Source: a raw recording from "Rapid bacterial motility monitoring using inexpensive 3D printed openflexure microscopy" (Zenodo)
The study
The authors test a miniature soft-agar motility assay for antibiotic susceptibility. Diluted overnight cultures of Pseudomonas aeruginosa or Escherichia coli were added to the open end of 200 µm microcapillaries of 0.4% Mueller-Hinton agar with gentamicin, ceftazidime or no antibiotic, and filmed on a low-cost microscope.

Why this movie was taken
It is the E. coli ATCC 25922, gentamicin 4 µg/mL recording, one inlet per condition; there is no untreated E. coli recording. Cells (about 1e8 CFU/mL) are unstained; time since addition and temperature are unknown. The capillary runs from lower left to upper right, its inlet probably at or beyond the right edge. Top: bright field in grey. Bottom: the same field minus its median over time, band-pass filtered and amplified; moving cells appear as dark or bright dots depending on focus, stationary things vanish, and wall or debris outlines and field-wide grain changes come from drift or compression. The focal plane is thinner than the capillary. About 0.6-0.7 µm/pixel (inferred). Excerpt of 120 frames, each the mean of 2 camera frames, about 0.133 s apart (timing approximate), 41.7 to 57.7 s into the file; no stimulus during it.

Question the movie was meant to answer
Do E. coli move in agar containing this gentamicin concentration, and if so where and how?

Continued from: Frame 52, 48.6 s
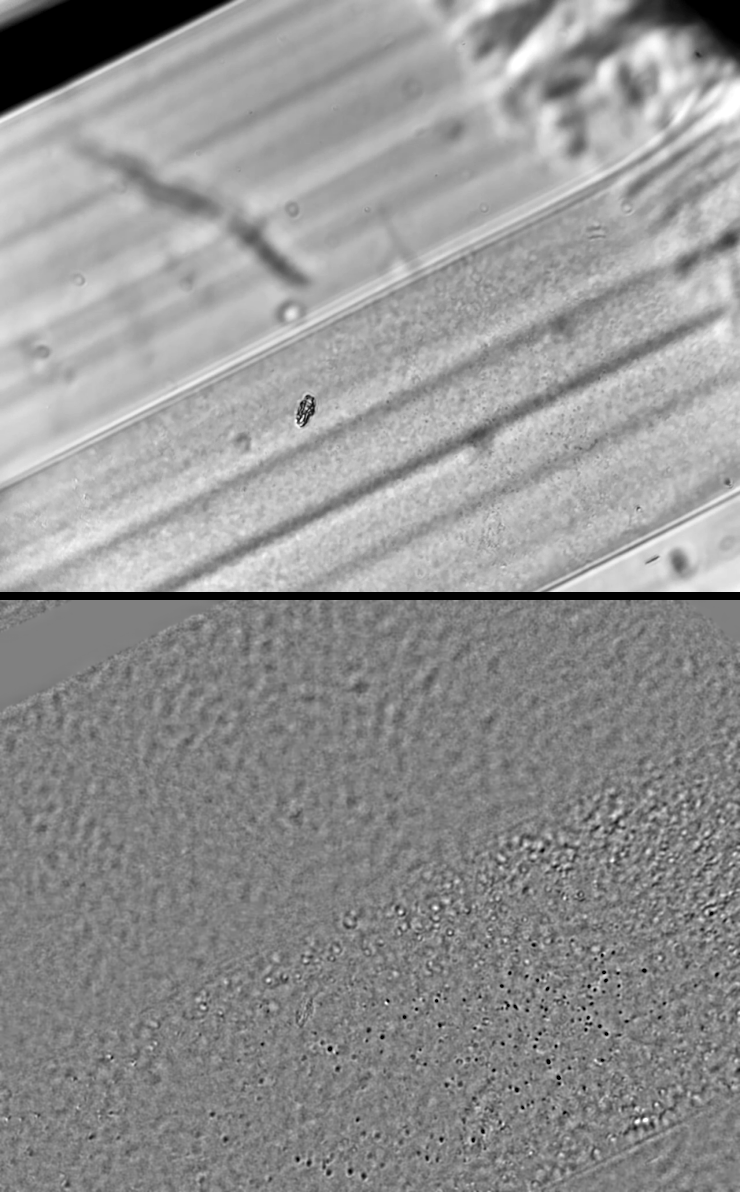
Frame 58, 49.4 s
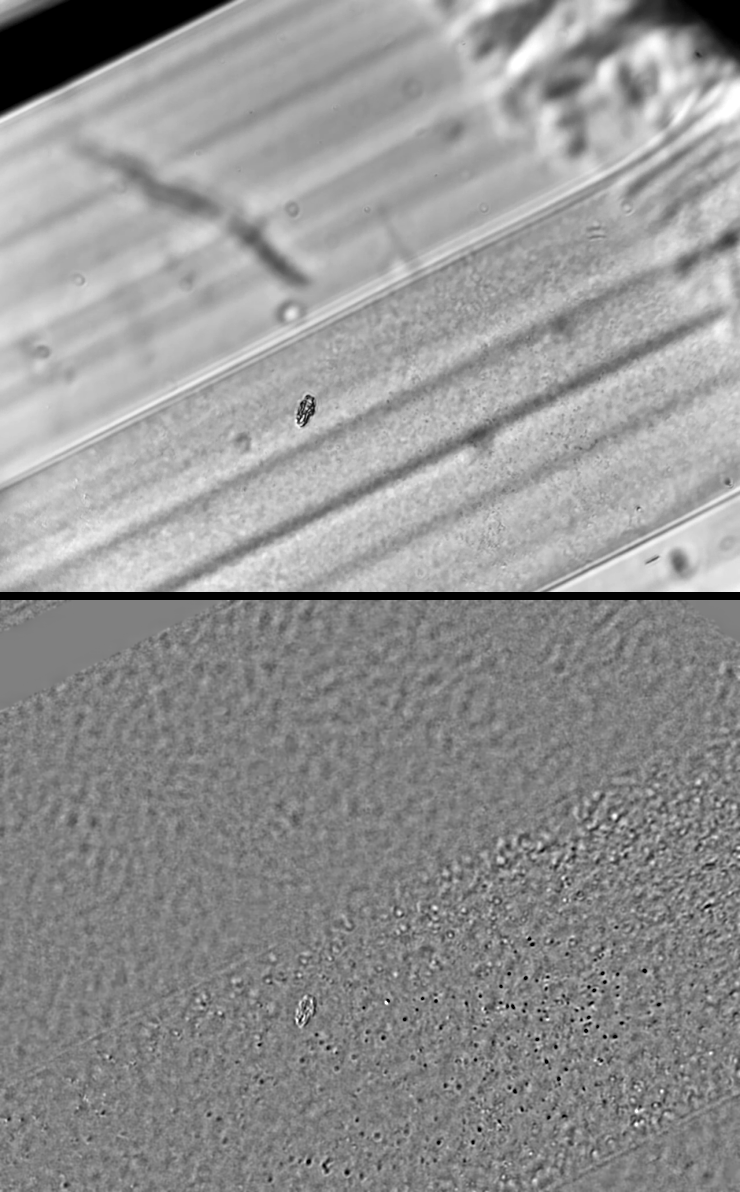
A brief disturbance leaves the inward current unchanged. At about 49.0 s the wall and debris outlines sharpen together for a moment and then largely fade, a displacement of the view by only about 0.1 µm, so this is a small jolt or refocus rather than a biological response. Cells keep moving inward across it, typically by 0.6 µm in this 0.8 s, with the fastest moving about 4 µm. The jolt neither washes cells along nor reverses them, so the drift is not a recoil from handling at this moment and must have a steadier source.

One such source could be evaporation. In other work, when one end of a capillary is open to air and the other is fed by liquid, evaporation draws liquid steadily toward the drying end (PMC10116593). Whether this capillary's far end was open is unknown. Swelling of the gel is another possibility.

The conspicuous cell beside the debris fades as it slips inward, now 4-5 µm from its start. None of these movements shows whether gentamicin-exposed motors are turning.

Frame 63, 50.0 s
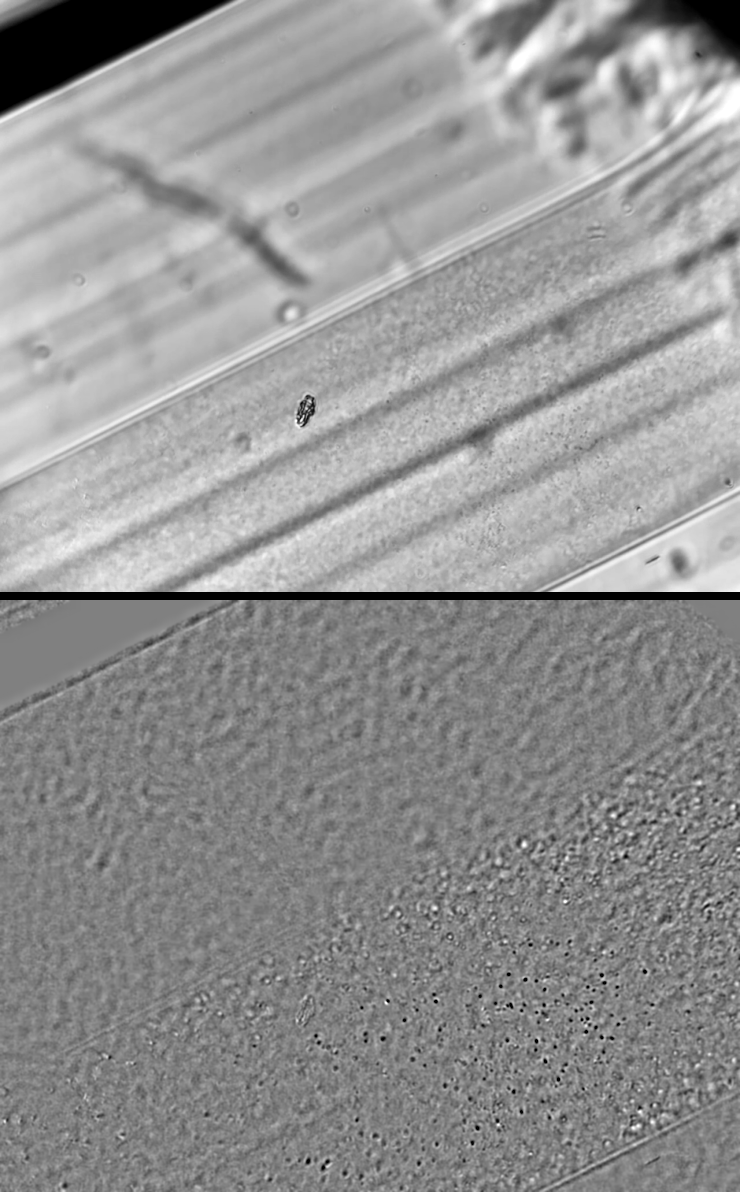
The inward drift persists, and the same route is used again. At about 49.6 s a further cell passes, at nearly 4 µm/s, the point at the inlet side of the crowded patch that others passed at 44.0 and 45.1 s. Two more follow behind at about 5 µm/s. Cells that share a path and a speed, seconds apart, are probably riding one stream. I can follow no move away from the common direction. The cell beside the debris has become too faint to follow confidently, after slipping 4-5 µm inward.

The layout of the cells suggests where the stream could run. Compact cells lie in mid-lumen, while those toward both side walls are blurred. Cells lying along the curved inner plastic would look like this if the focal plane met that surface near mid-lumen, although cells spread through the gel and refraction by the capillary could look similar. If so, liquid could be creeping between gel and plastic; cracks in the gel would serve as well. Permanently stuck cells would vanish in the subtraction, so their number is unknown. Gentamicin's contribution remains undetermined.

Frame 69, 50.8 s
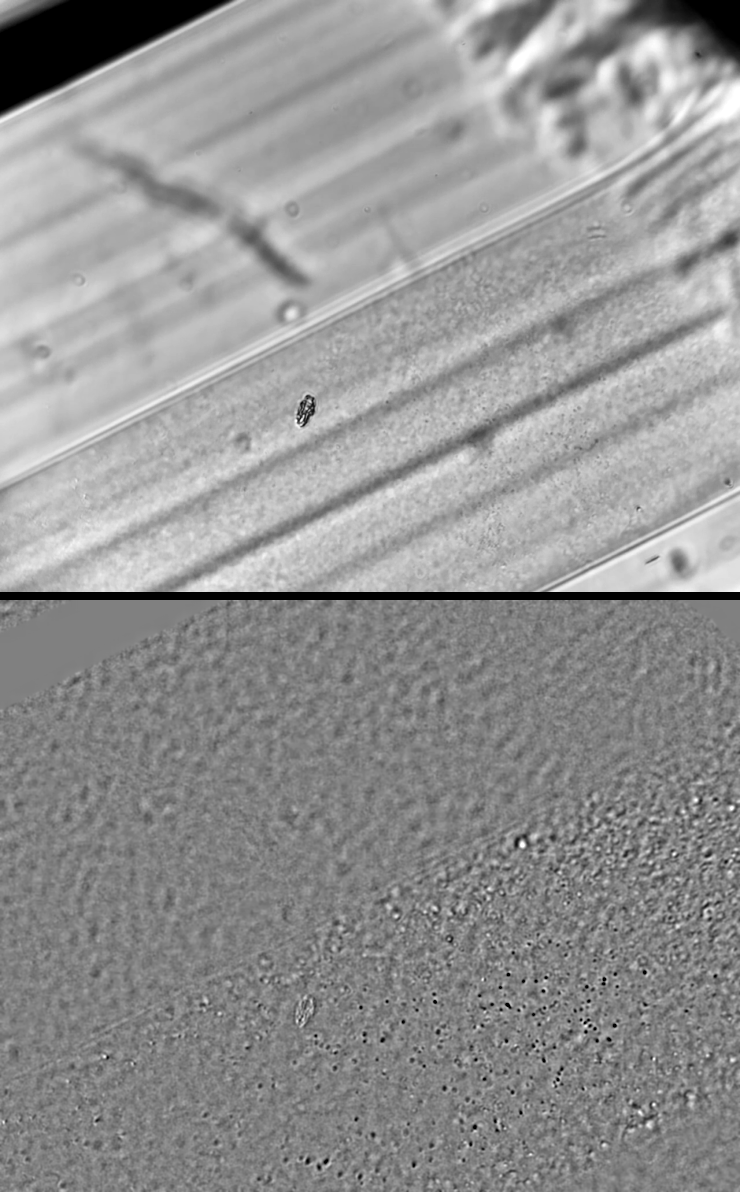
One cell at the side wall changes on its own while the population keeps drifting inward. This blurred cell, toward the presumed inlet, strengthens over about half a second from a bright spot into an adjacent dark and bright pair. Its neighbours do not follow, and the change persists while the debris outline flares and fades, so drift of the view alone is a poor explanation. The cell has probably changed depth or tilt, either of which could reshape an out-of-focus image. It shifts by less than about a micrometre, so it is among the slower cells. Brownian motion, a tumbling ride in the current, or a weakly driven flagellar bundle could each produce this.

Elsewhere cells move inward by typically 0.7 µm in 0.8 s, and several exceed 3 µm. Of the 40 followed since the start, nearly all lie farther inward, typically by about 14 µm after 9 s, although still cells escape this count. Transport with small individual changes is the pattern, and gentamicin's part in it is still unknown.

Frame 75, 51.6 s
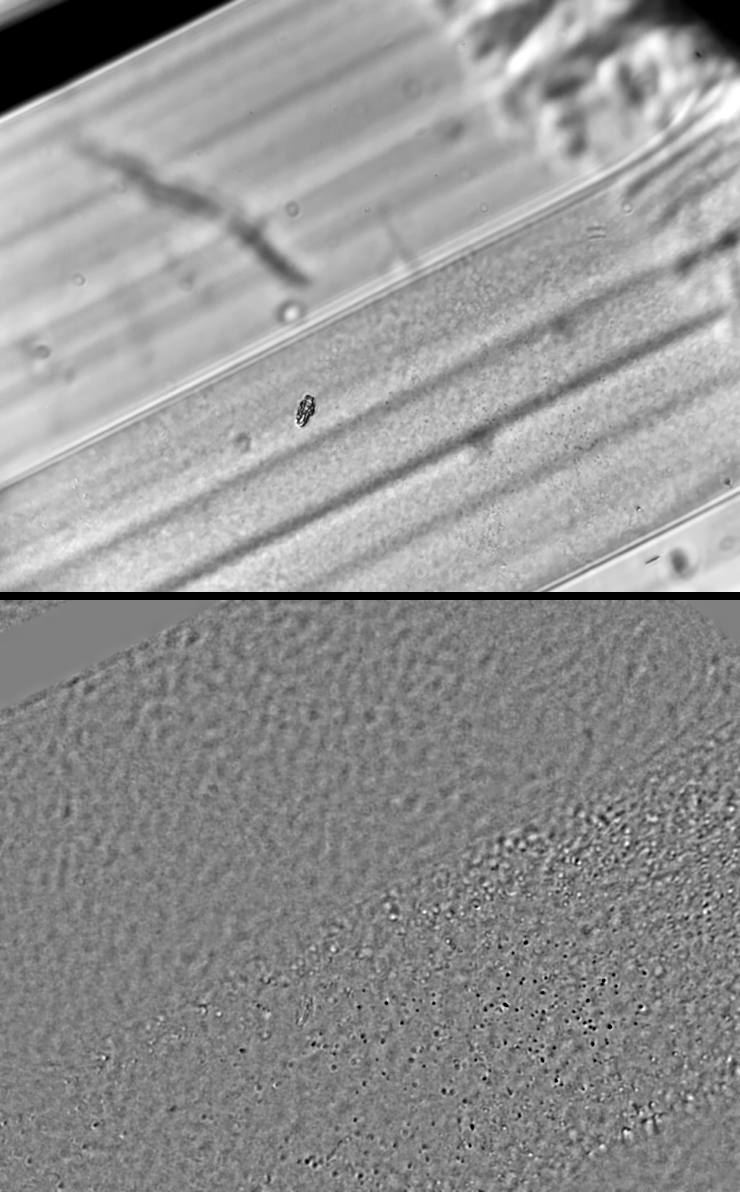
The side-wall cell that stood out at 50.8 s now loses its distinctive signal, while the inward drift of the population goes on. Its bright-and-dark pair weakens gradually and no longer stands out from its neighbours by 51.6 s, so the conspicuous change was a transient of about a second. The debris outline fades, returns and fades again meanwhile, so drift of the view alone does not explain the cell's steadier decline.

The cell may have rocked or shifted depth and come back, as a loosely confined or tethered cell would, or turned as liquid carried it past. I see no fast track leading away, and Brownian rocking needs no working motor.

Nine in ten of the compact cells followed over this interval move inward, typically by 0.9 µm in 0.8 s and up to about 6 µm. This holds 10 s into the excerpt, without reversal or clear slowing, which favours a steady driving force such as flow over bursts of swimming. Gentamicin's effect remains undetermined.

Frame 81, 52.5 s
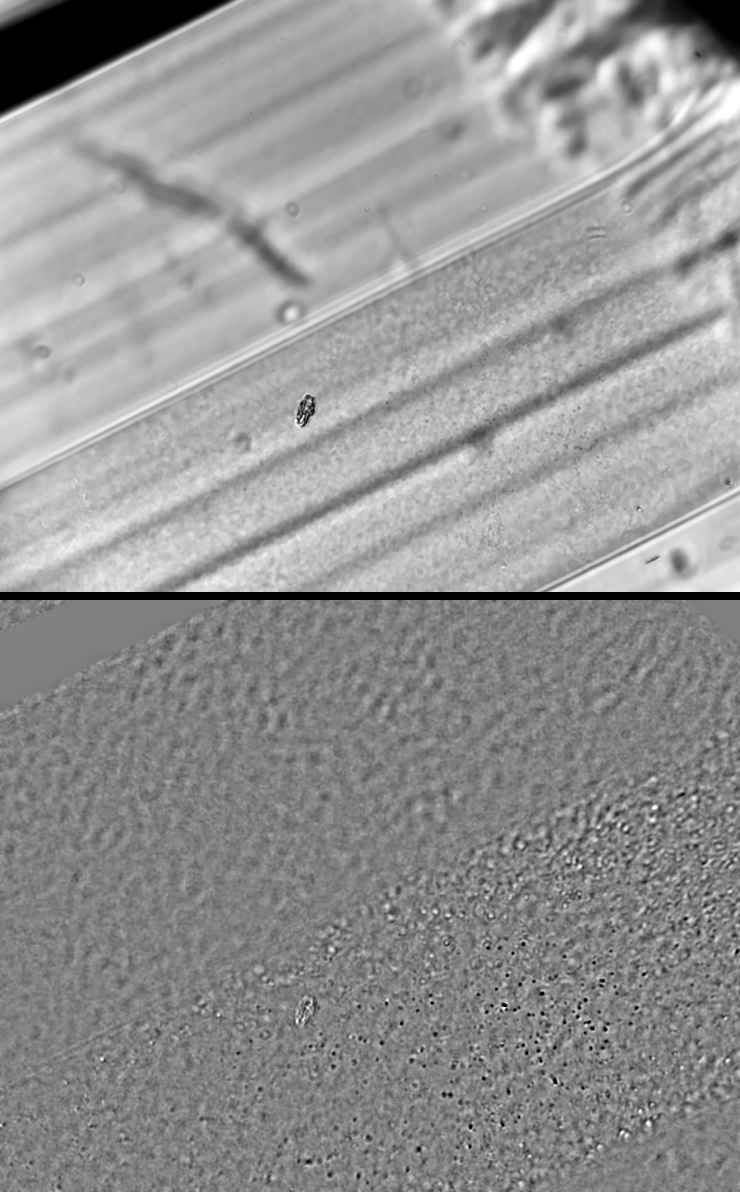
The population keeps creeping inward, with no free run that I can follow. Compact cells shift by typically 0.6 µm over these 0.8 s, a few by 3-4 µm. The blurred cells along the wall lose contrast together as the debris outline strengthens, so slight drift or refocus explains their fading better than swimming does. The side-wall cell that faded by 51.6 s is still there: a fainter bright spot with a dark edge persists within about a micrometre of its place, so it dimmed rather than left.

The cells' history offers another reason for weak propulsion. They come from a diluted overnight culture, and E. coli in stationary phase often swim poorly: cyclic-di-GMP is thought to rise then and recruit YcgR, which slows the flagellar motor (PMC10140304), and flagellar gene expression falls. Some cells may therefore have arrived with few or braked flagella, before gentamicin acted. Such cells would be carried by a current just as readily. Poor starting motility, tight agar and drug damage would all look alike here, and only an untreated E. coli inlet could begin to separate them.

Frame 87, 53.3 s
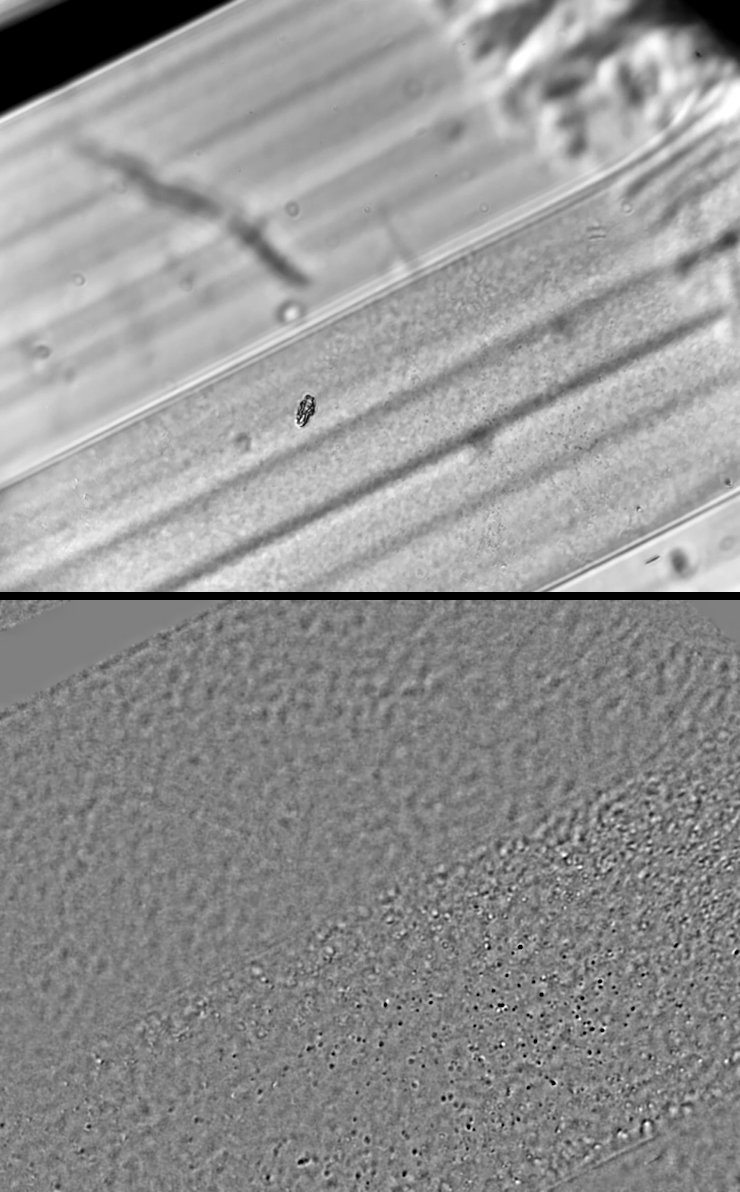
The inward drift continues unchanged in kind: 84% of the compact cells followed move deeper over these 0.8 s, typically by 0.6 µm, with the fastest reaching about 5 µm. The blurred cells along the wall creep the same way by nearly 1 µm. The debris outline nearly cancels while compact cells stay distinct, so the contrast changes since 52.5 s are mostly drift of the view easing, not cells stopping or starting.

Oxygen is another possible limit on swimming. In other work, E. coli without oxygen swim well only if they can ferment a sugar, and Mueller-Hinton medium offers little free sugar. At about 1e8 cells/mL, respiration could probably draw oxygen down over tens of minutes where resupply is slow. A current of about 1 µm/s would bring little oxygen over these distances compared with its own diffusion. The proton motive force that turns the motors could then fall. The same fall would slow gentamicin uptake, which depends on the membrane potential (PMC8739286), so poor motility need not mean a larger dose inside the cell. Neither oxygen nor elapsed time is known here, so this remains a guess.

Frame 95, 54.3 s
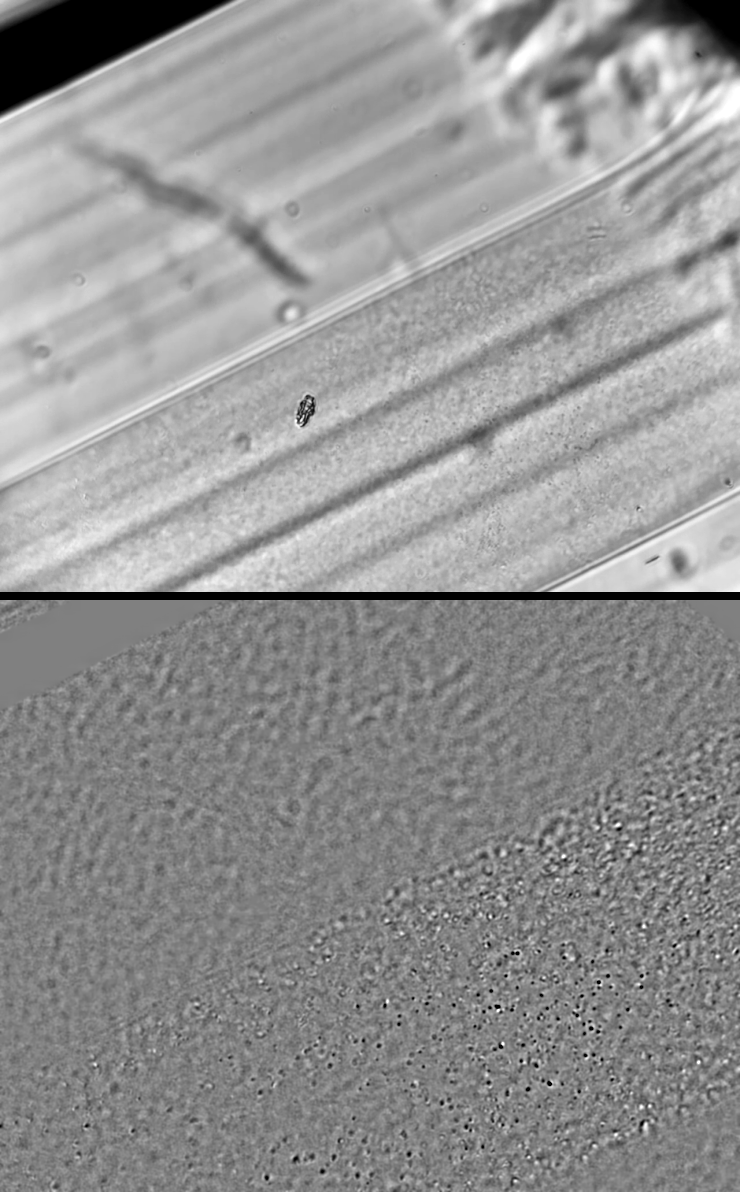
The cells are carried inward more visibly over this longer interval, again without a free run. Over 1.1 s they shift by typically 0.8 µm, and thirteen of about 150 followed move more than 3 µm inward while none moves that far outward. At about 54.1 s a fourth cell passes the point at the inlet side of the crowded patch that others passed at 44.0, 45.1 and 49.6 s, at a similar 3-4 µm/s, so the stream there has been steady for 10 s. The debris outline flares and then nearly cancels while these cells keep moving, so the passing contrast change is drift of the view rather than a burst of activity.

Being carried does not mean the motors are silent. In a swimming E. coli, the flagellar bundle spins at roughly 100 turns per second and the body counter-rotates at about 10-25 per second. A cell in a pore or a stream could keep rotating, yet frames averaged and spaced about 0.133 s apart would not resolve that. The movie therefore shows where cells go, not whether gentamicin-exposed motors still turn.

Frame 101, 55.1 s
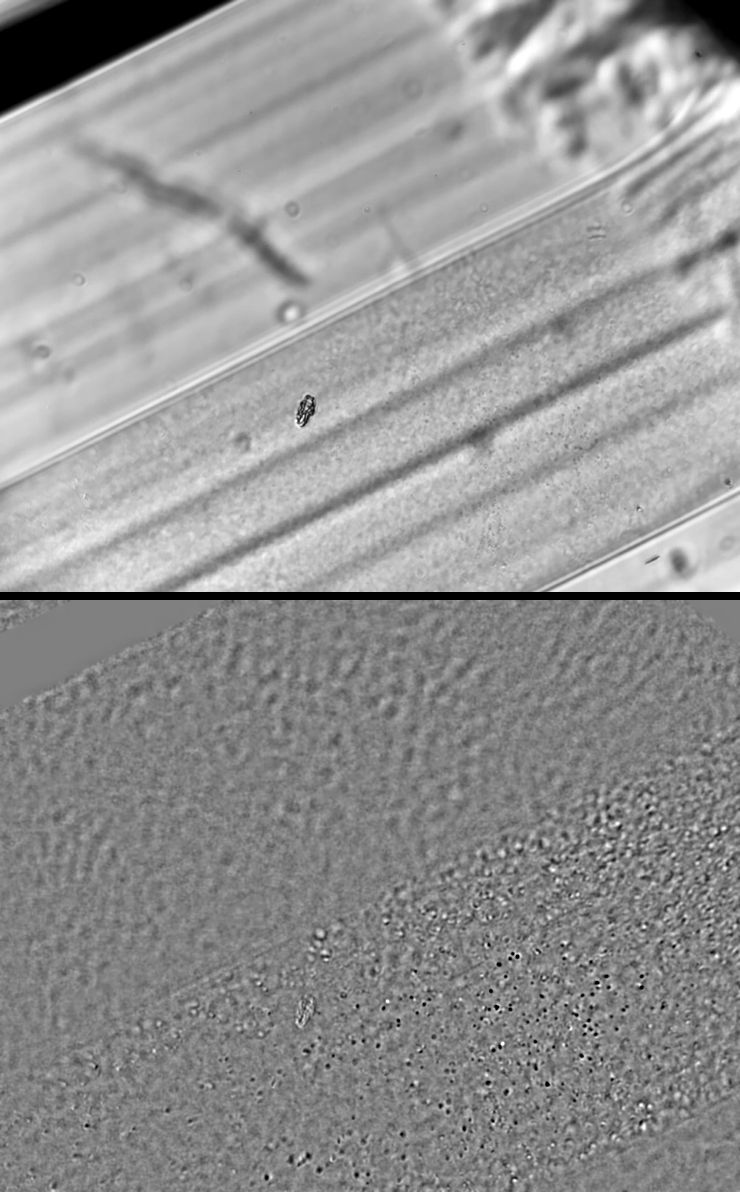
A small group of blurred cells at the side wall, just beyond the debris, probably shifts or changes depth while the population keeps drifting inward. Its signal strengthens late in the interval and stays clear at 55.0 s, when the debris outline weakens, so drift of the view alone fits poorly. The group makes no clear move along the wall, and Brownian jostling or a turn in slow fluid could cause the change. Farther toward the inlet, many wall cells lose contrast together, which is more likely a focus change. Compact cells move inward by typically 0.5 µm in 0.8 s, the fastest by 5 µm.

This bears on the possible gap between gel and plastic. In other work, E. coli swimming beside a solid surface tend to stay near it and trace circles, because the body and flagellar bundle counter-rotate against the surface. The paths here bend, but several cells share the same bends and none circles, so the routes look set by the passage rather than by each cell. Any gap therefore probably holds few vigorous swimmers in focus, or is too tight for them to circle; neither possibility isolates gentamicin's effect.

